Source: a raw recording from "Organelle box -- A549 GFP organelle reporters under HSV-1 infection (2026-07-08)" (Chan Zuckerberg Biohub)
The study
Live A549 human lung adenocarcinoma cells, each well carrying one GFP-tagged organelle marker (SEC61B, TOMM20, TOMM70, PEX3 or ATP1B3), are imaged uninfected or with mCherry-tagged herpes simplex virus 1 (HSV-1) at MOI 3. For PEX3 there are 32 infected fields (wells B4, C4) and 18 uninfected fields (A4, D4).

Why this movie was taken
It is one of many fields collected to record organelles alongside infection; nobody chose it for what it shows, and it may be uneventful. Virus was added at 0 h. Top left: GFP-PEX3, a peroxisome marker (maximum projection, perhaps not the cells' whole depth). Top right: label-free phase reconstructed from brightfield, one plane. Bottom left: viral mCherry, which fills infected cells, one plane. Bottom right: Hoechst (DNA), one plane. Spinning-disk confocal, 0.351 µm per pixel, 7 frames at 0, 3, 6, 9, 12, 15 and 18 h. Cells can move, divide or detach unseen between frames. Fluorescence is reduced in size, with gamma 0.7 and fixed contrast; bright parts can saturate. Bleaching, drift and focus are uncorrected.

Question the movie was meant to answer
Over 18 h after HSV-1 is added, do the mCherry signal, peroxisome marker, nuclei and cell shape change, and if so when and in which cells?

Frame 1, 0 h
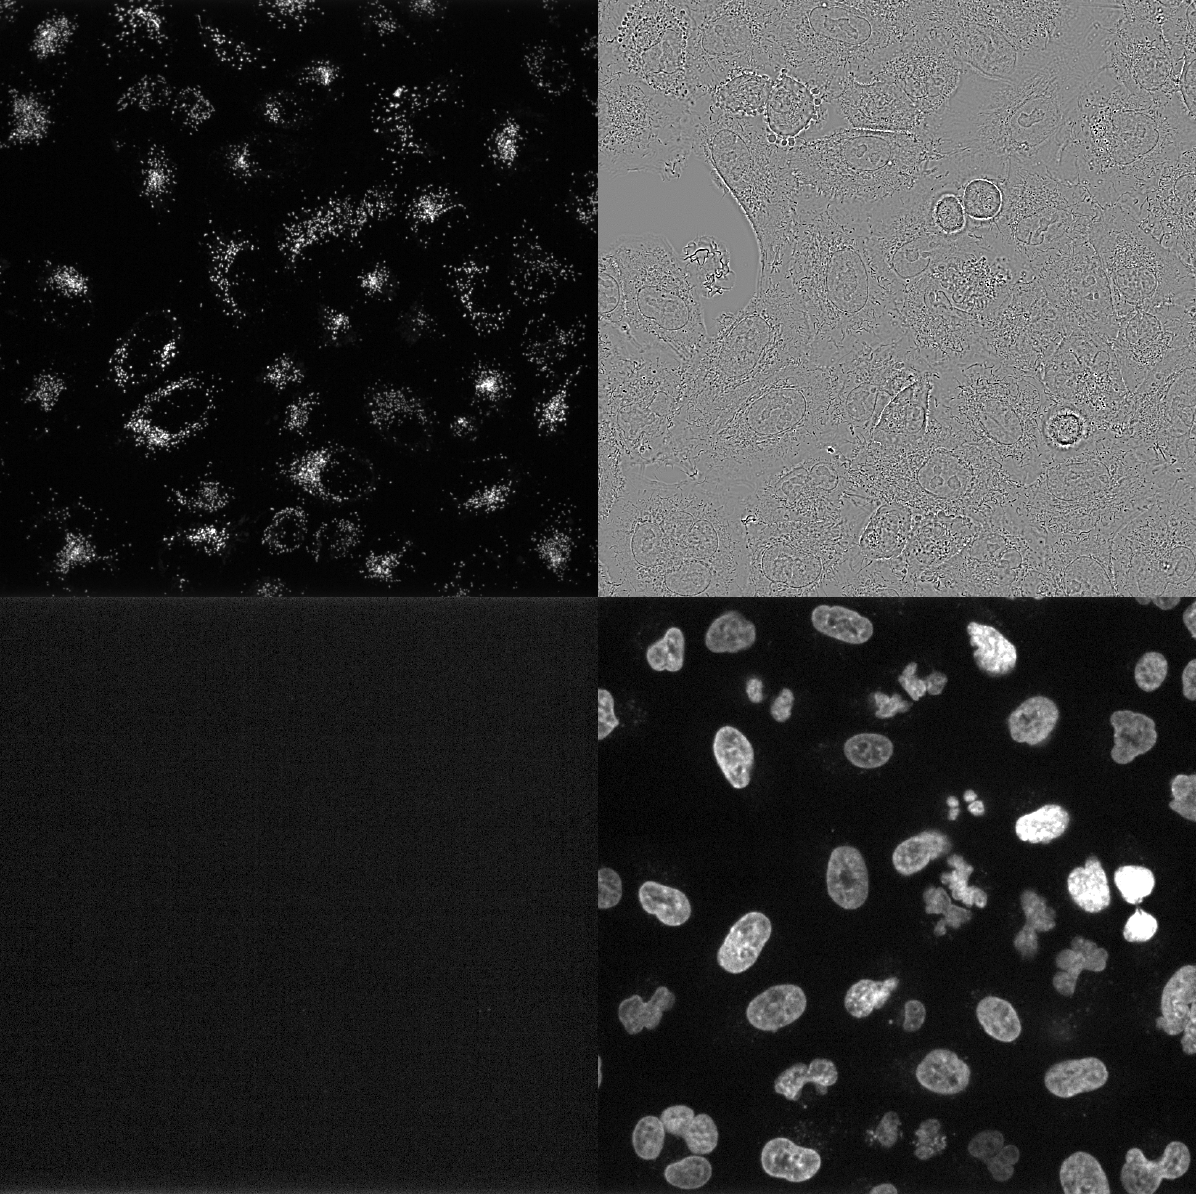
These A549 lung epithelial cells are at the start of infection: HSV-1 has just been added and no viral mCherry rises above background, so no cell yet shows reporter expression. The virus must first fuse with the cell, travel along microtubules to the nucleus and inject its DNA there before its genes can be read. At MOI 3 most cells should receive virus, though not all at the same pace.

GFP-PEX3 sits in the membrane of peroxisomes, which break down fatty acids and peroxide and support antiviral signalling. Here they are separate puncta, packed beside the nucleus in many cells and wrapped around it in others. PEX3 brightness already differs between cells, so each cell is best compared with itself later.

The layer is mostly spread and attached, with gaps. Many nuclei are smooth ovals with textured chromatin. Two adjacent ones are compact, very Hoechst-bright and drawn out toward each other, so they are probably daughters that have just separated. Other nuclei are lobed or split into several pieces, and one cell holds four. Two touching rounded cells show only small DNA pieces in this plane; they could be daughters of an uneven division or dying cells. Lobed and paired nuclei also occur in an uninfected well at this time, so they belong to the culture rather than the virus and may reflect faulty divisions. The experiment asks whether peroxisomes, nuclei and cell shape change as mCherry appears.

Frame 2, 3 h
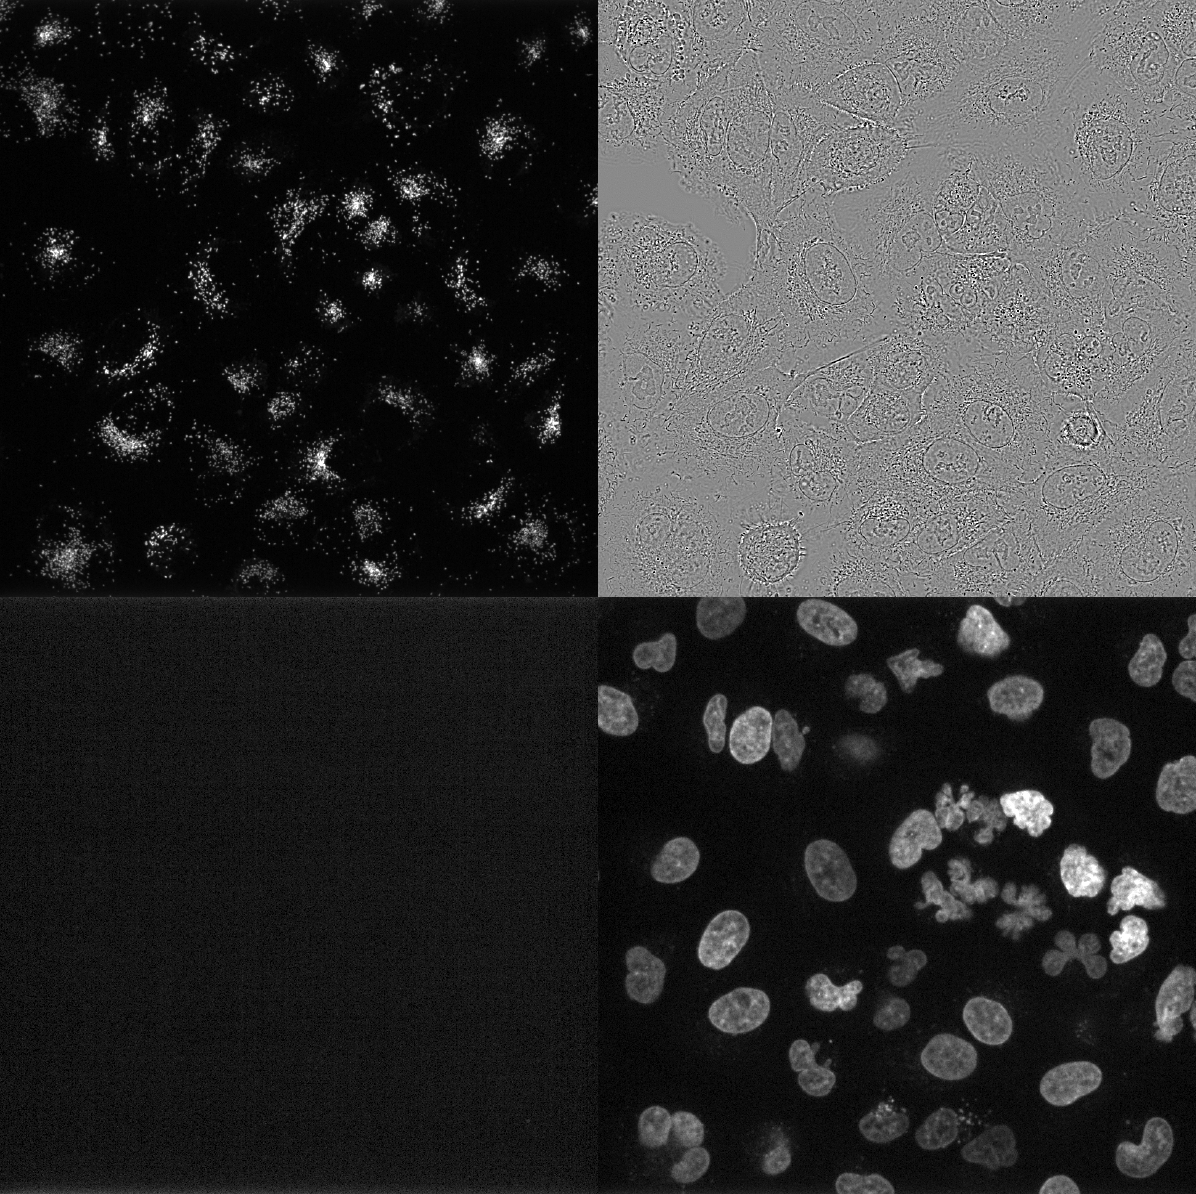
No cell yet shows viral mCherry above background, so reporter expression is still undetectable at 3 h. In other cells the immediate-early protein ICP4 is already in nuclear foci by 2 h (PMC6832731), so the virus may be ahead of its reporter, which must still accumulate and mature.

The clearest changes look like cells leaving mitosis. The two touching rounded cells seem to have flattened, with larger, lobed nuclei and dense PEX3 clusters in their place, so they were more likely daughters whose chromosomes re-formed irregular nuclei than dying cells. The very Hoechst-bright pair has expanded into textured nuclei, supporting recent division, and other small paired nuclei seem to have enlarged similarly. Their persistent lobing suggests faulty chromosome segregation, cause unknown.

Neighbours have partly spread into the gap. One cell near the bottom has rounded up, perhaps for division or through stress. Peroxisomes remain separate puncta, shifting with their cells, with no clear overall change.

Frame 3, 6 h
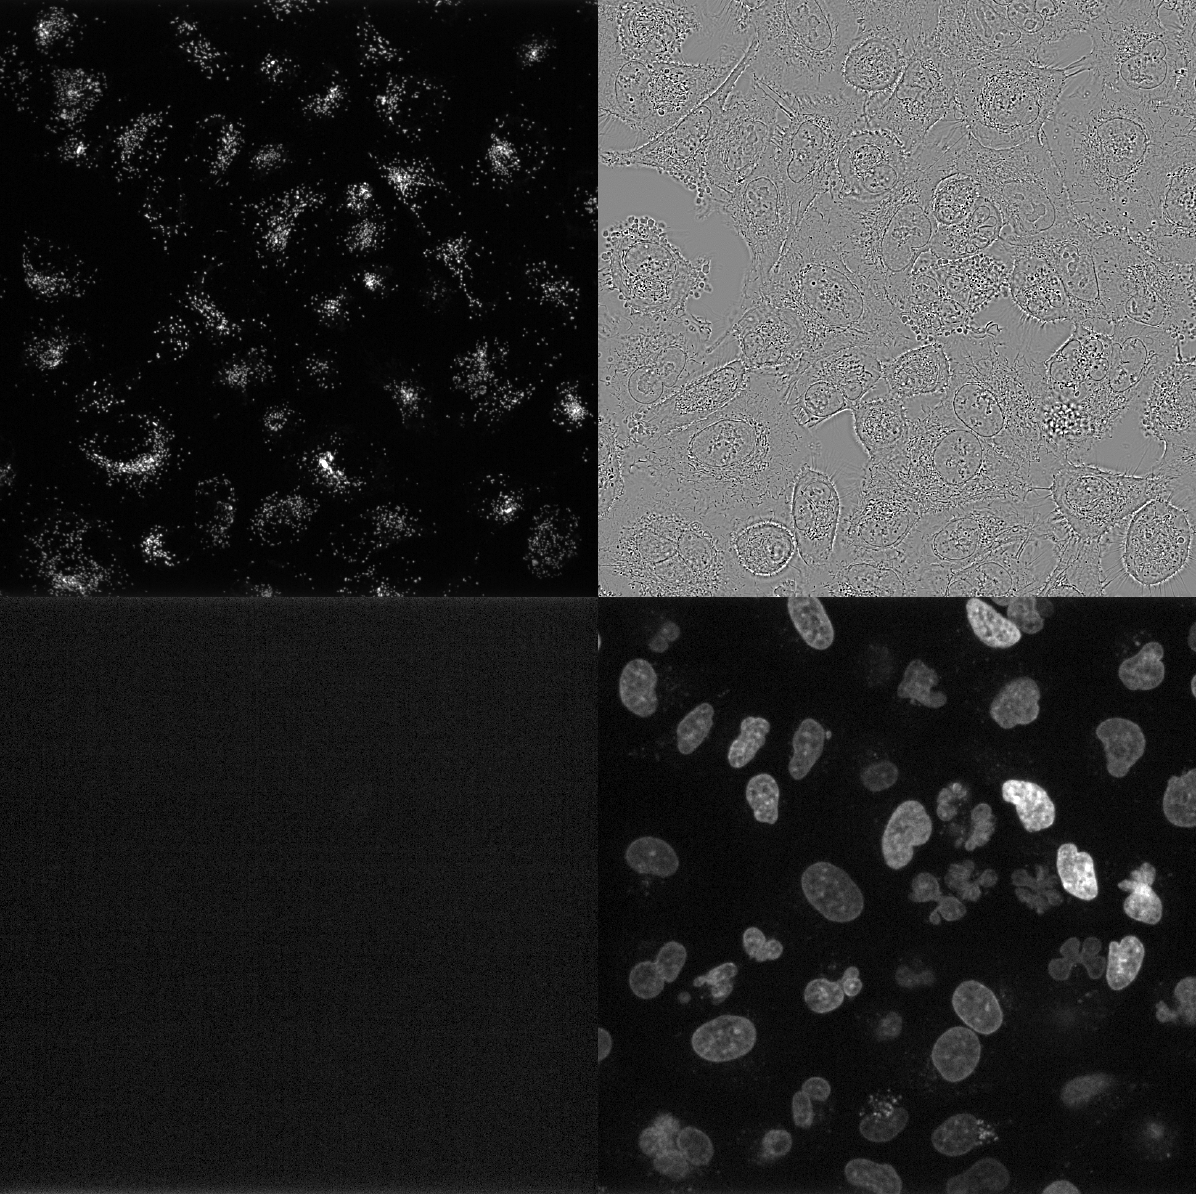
Many cells are pulling in their edges and thickening before viral mCherry is readily detectable. New gaps open in the layer, spiky retraction fibres mark several borders, and the isolated cell beside the large gap has a blebbed margin. Two cells at lower right are rounder, and their nuclei have blurred, probably lifting out of the focal plane. In uninfected fields at this time the cells are flat and closing their gaps, so the retraction is more likely an early effect of infection than general stress or imaging. In fibroblasts, HSV-1 lowers expression of many integrin-adhesion genes within 8 h through its host-shutoff protein (PMC7925104), which could weaken attachment, though nothing here reports that.

The only hint of reporter is a trace barely above noise in a rounded cell near the centre, apparently one of the pair that was rounded at 0 h.

A small round cell that held only DNA specks has become a cluster of blebs, consistent with apoptosis. The cell that had rounded near the bottom stays round with one small nucleus, which argues against division. Elsewhere, one large oval nucleus appears replaced by two smaller ones, a probable division. Many multilobed nuclei persist. Peroxisomes remain discrete puncta, but PEX3 signal across the field is about a sixth lower than at 3 h, while uninfected fields show no fall.

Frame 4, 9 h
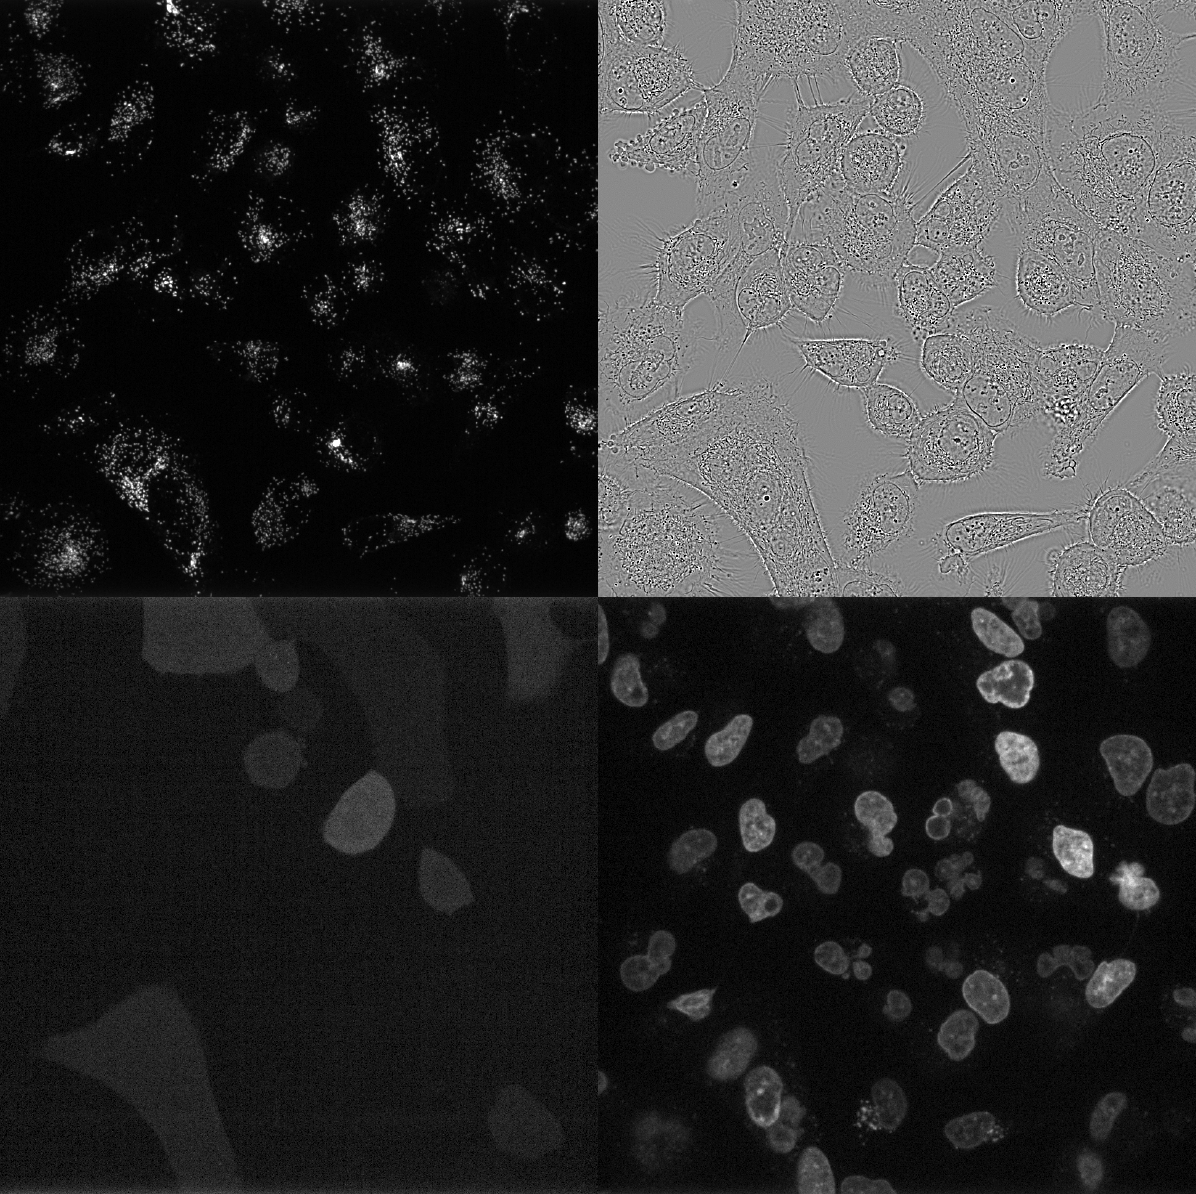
Viral gene expression has become clearly detectable: about ten cells now show mCherry, ranging from faint to the much brighter spiky cell near the centre. Their staggered brightness probably reflects differences in virus dose and speed of infection, so the negative neighbours may be delayed rather than uninfected.

Infected nuclei are also being reorganised. In one faintly positive spread cell, DNA is pushed into a bright rim around a dark, scalloped interior; a nucleus in the large lower-left cell has a partial rim, and two small nuclei in the brightest cell have become rings. In HSV-1 infection, growing viral replication compartments displace host chromatin this way (PMC6832731); these are probably the same, although viral DNA is not labelled separately. Multilobed nuclei in negative cells predate this change.

Retraction has widened the gaps from about 3% to 11% of the field, whereas uninfected layers are still closing theirs, so it is probably infection-linked. Yet many shrunken cells lack mCherry while several large positive cells remain flat: reporter level does not predict shape. The flat lower-left and top cells each enclose several nuclei that at 6 h seemed to lie in separate cells, which hints at local fusion, though overlap is possible.

Peroxisomes stay punctate, but PEX3 signal across the field is now about 30% below its 0 h level, a fall not seen in uninfected fields.

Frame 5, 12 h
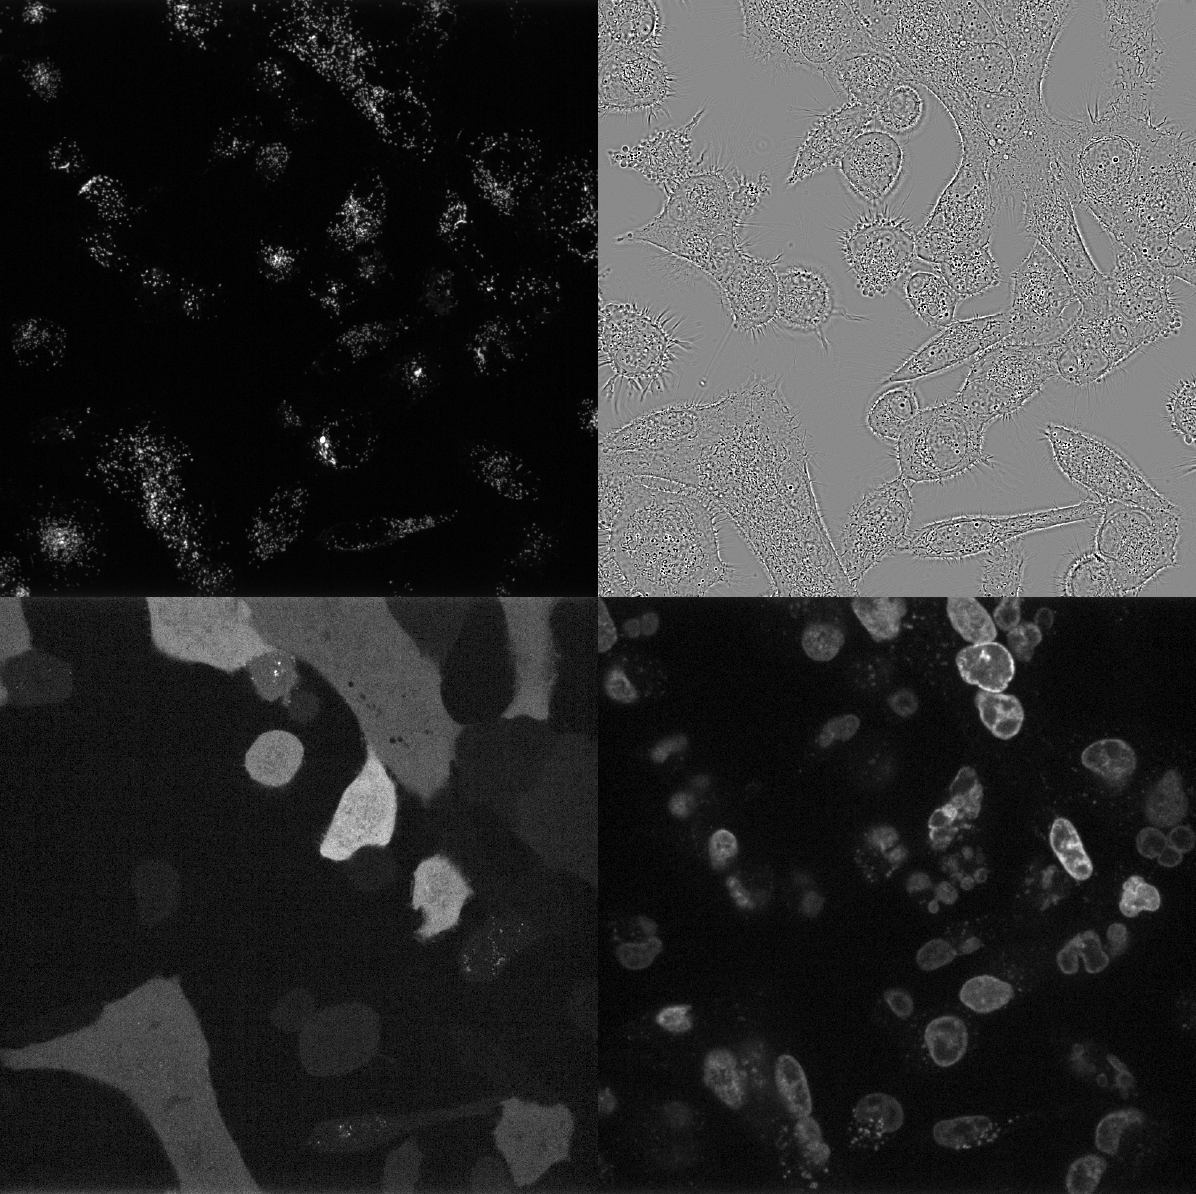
Viral gene expression is accelerating and spreading through the layer. Every cell positive at 9 h that can be followed is brighter, the ragged one beside the central cell has nearly caught it up, and many former negatives now show faint mCherry. This staggered rise supports delayed infection in many cells, although the peroxisome-rich cell at lower left is still negative. Sharp steps in mCherry between most neighbours argue against widespread cell fusion.

Nuclear remodelling has spread. The large positive cell at the top holds at least two rimmed nuclei whose DNA is pushed around dark compartments, and a nucleus near its lower right, smooth at 9 h, is now similarly divided where mCherry is only faint. Remodelling therefore does not simply track reporter level.

Retraction continues most strongly on the left, where many cells remain negative or faint, and gaps have doubled to about a fifth of the field. Bright mCherry specks in a few cells could be lysosomal protein or ingested debris.

PEX3 puncta stay separate and are widely spread in the large top cell, but the field's PEX3 signal has dropped to about half its 0 h level. Uninfected fields hold or gain PEX3 as their cells multiply. A plausible reason is that host shutoff, which destroys host mRNA and suppresses host transcription (PMC7925104), stops peroxisomal protein being renewed; rounding and focus could add to it.

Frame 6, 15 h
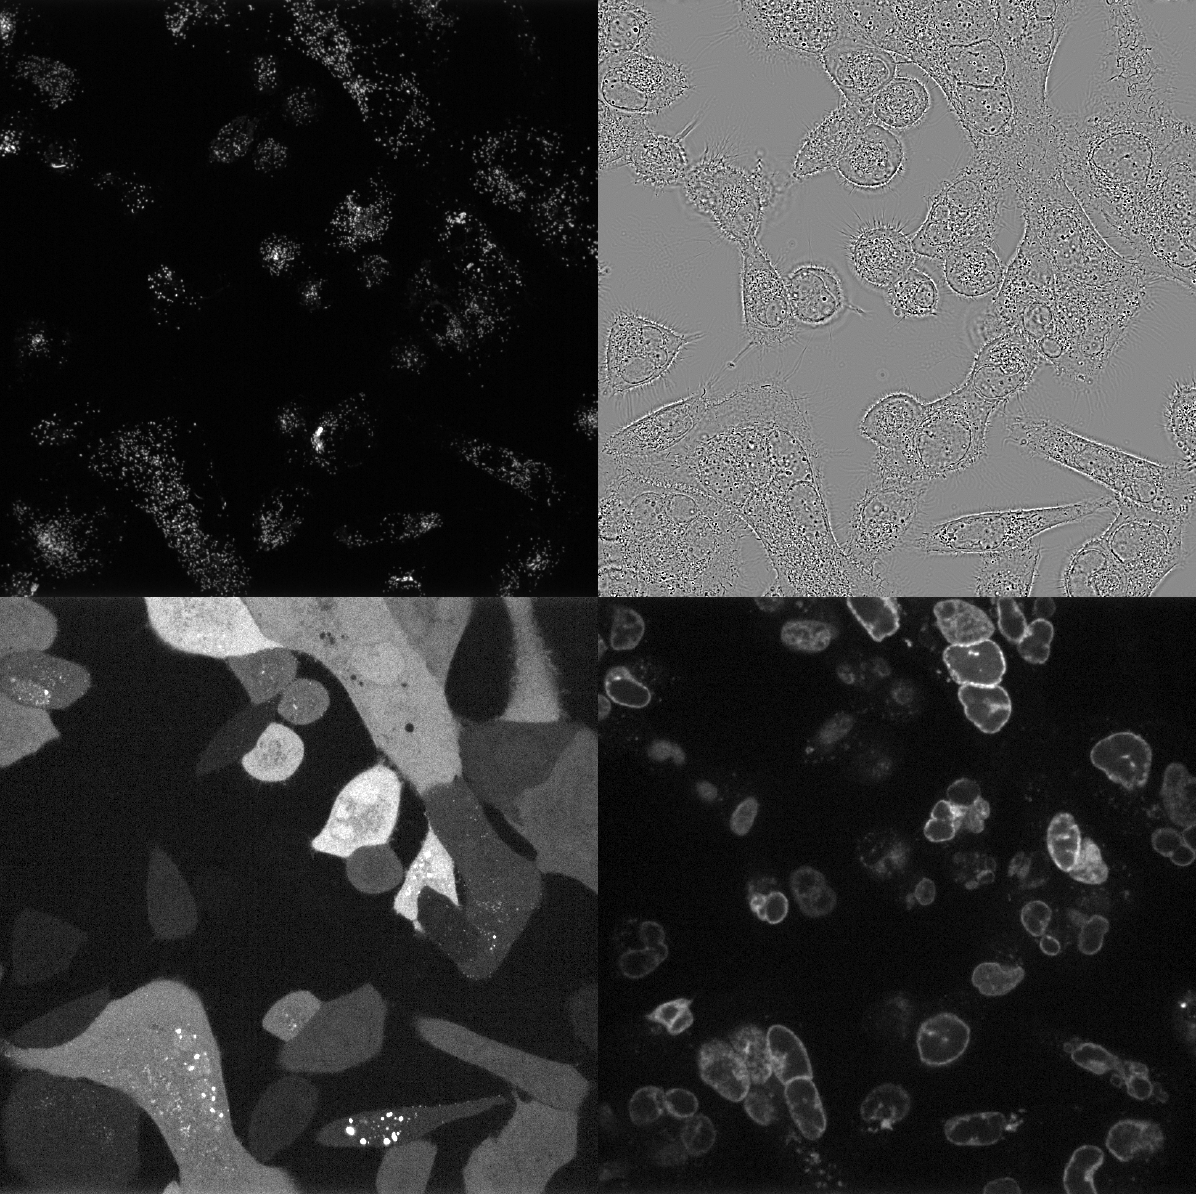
Viral gene expression has now reached most attached cells, though several rounded cells on the left and left of centre are still at or close to background. Earlier positives are brighter, and the peroxisome-rich cell at lower left, negative at 12 h, has turned faintly positive, so many negatives were delayed rather than spared. Borders between bright and dim neighbours stay sharp, again arguing against widespread fusion.

Nuclear remodelling has advanced: the nuclei of the large top cell are more hollow, and DNA-rimmed nuclei now occur in many dimmer cells, consistent with enlarging replication compartments. mCherry is also enriched over a nucleus in that top cell and over rounded nuclear areas in the central cell.

Large mCherry globules have appeared in the large lower-left cell and the bottom spindle cell, which had only small specks at 12 h. Lysosomal or autophagic accumulation is plausible, as is aggregation.

Retraction has levelled off, with gaps still about a fifth of the field, and was not one-way. Several cells on the right and one spiky cell at far left have re-spread, whereas the bright ragged cell has narrowed into a fork against a spreading, dimmer neighbour. PEX3 puncta are more dispersed in the re-spread cells on the right, probably reflecting shape, while dense clusters persist elsewhere; total PEX3 signal holds at about half its 0 h level.

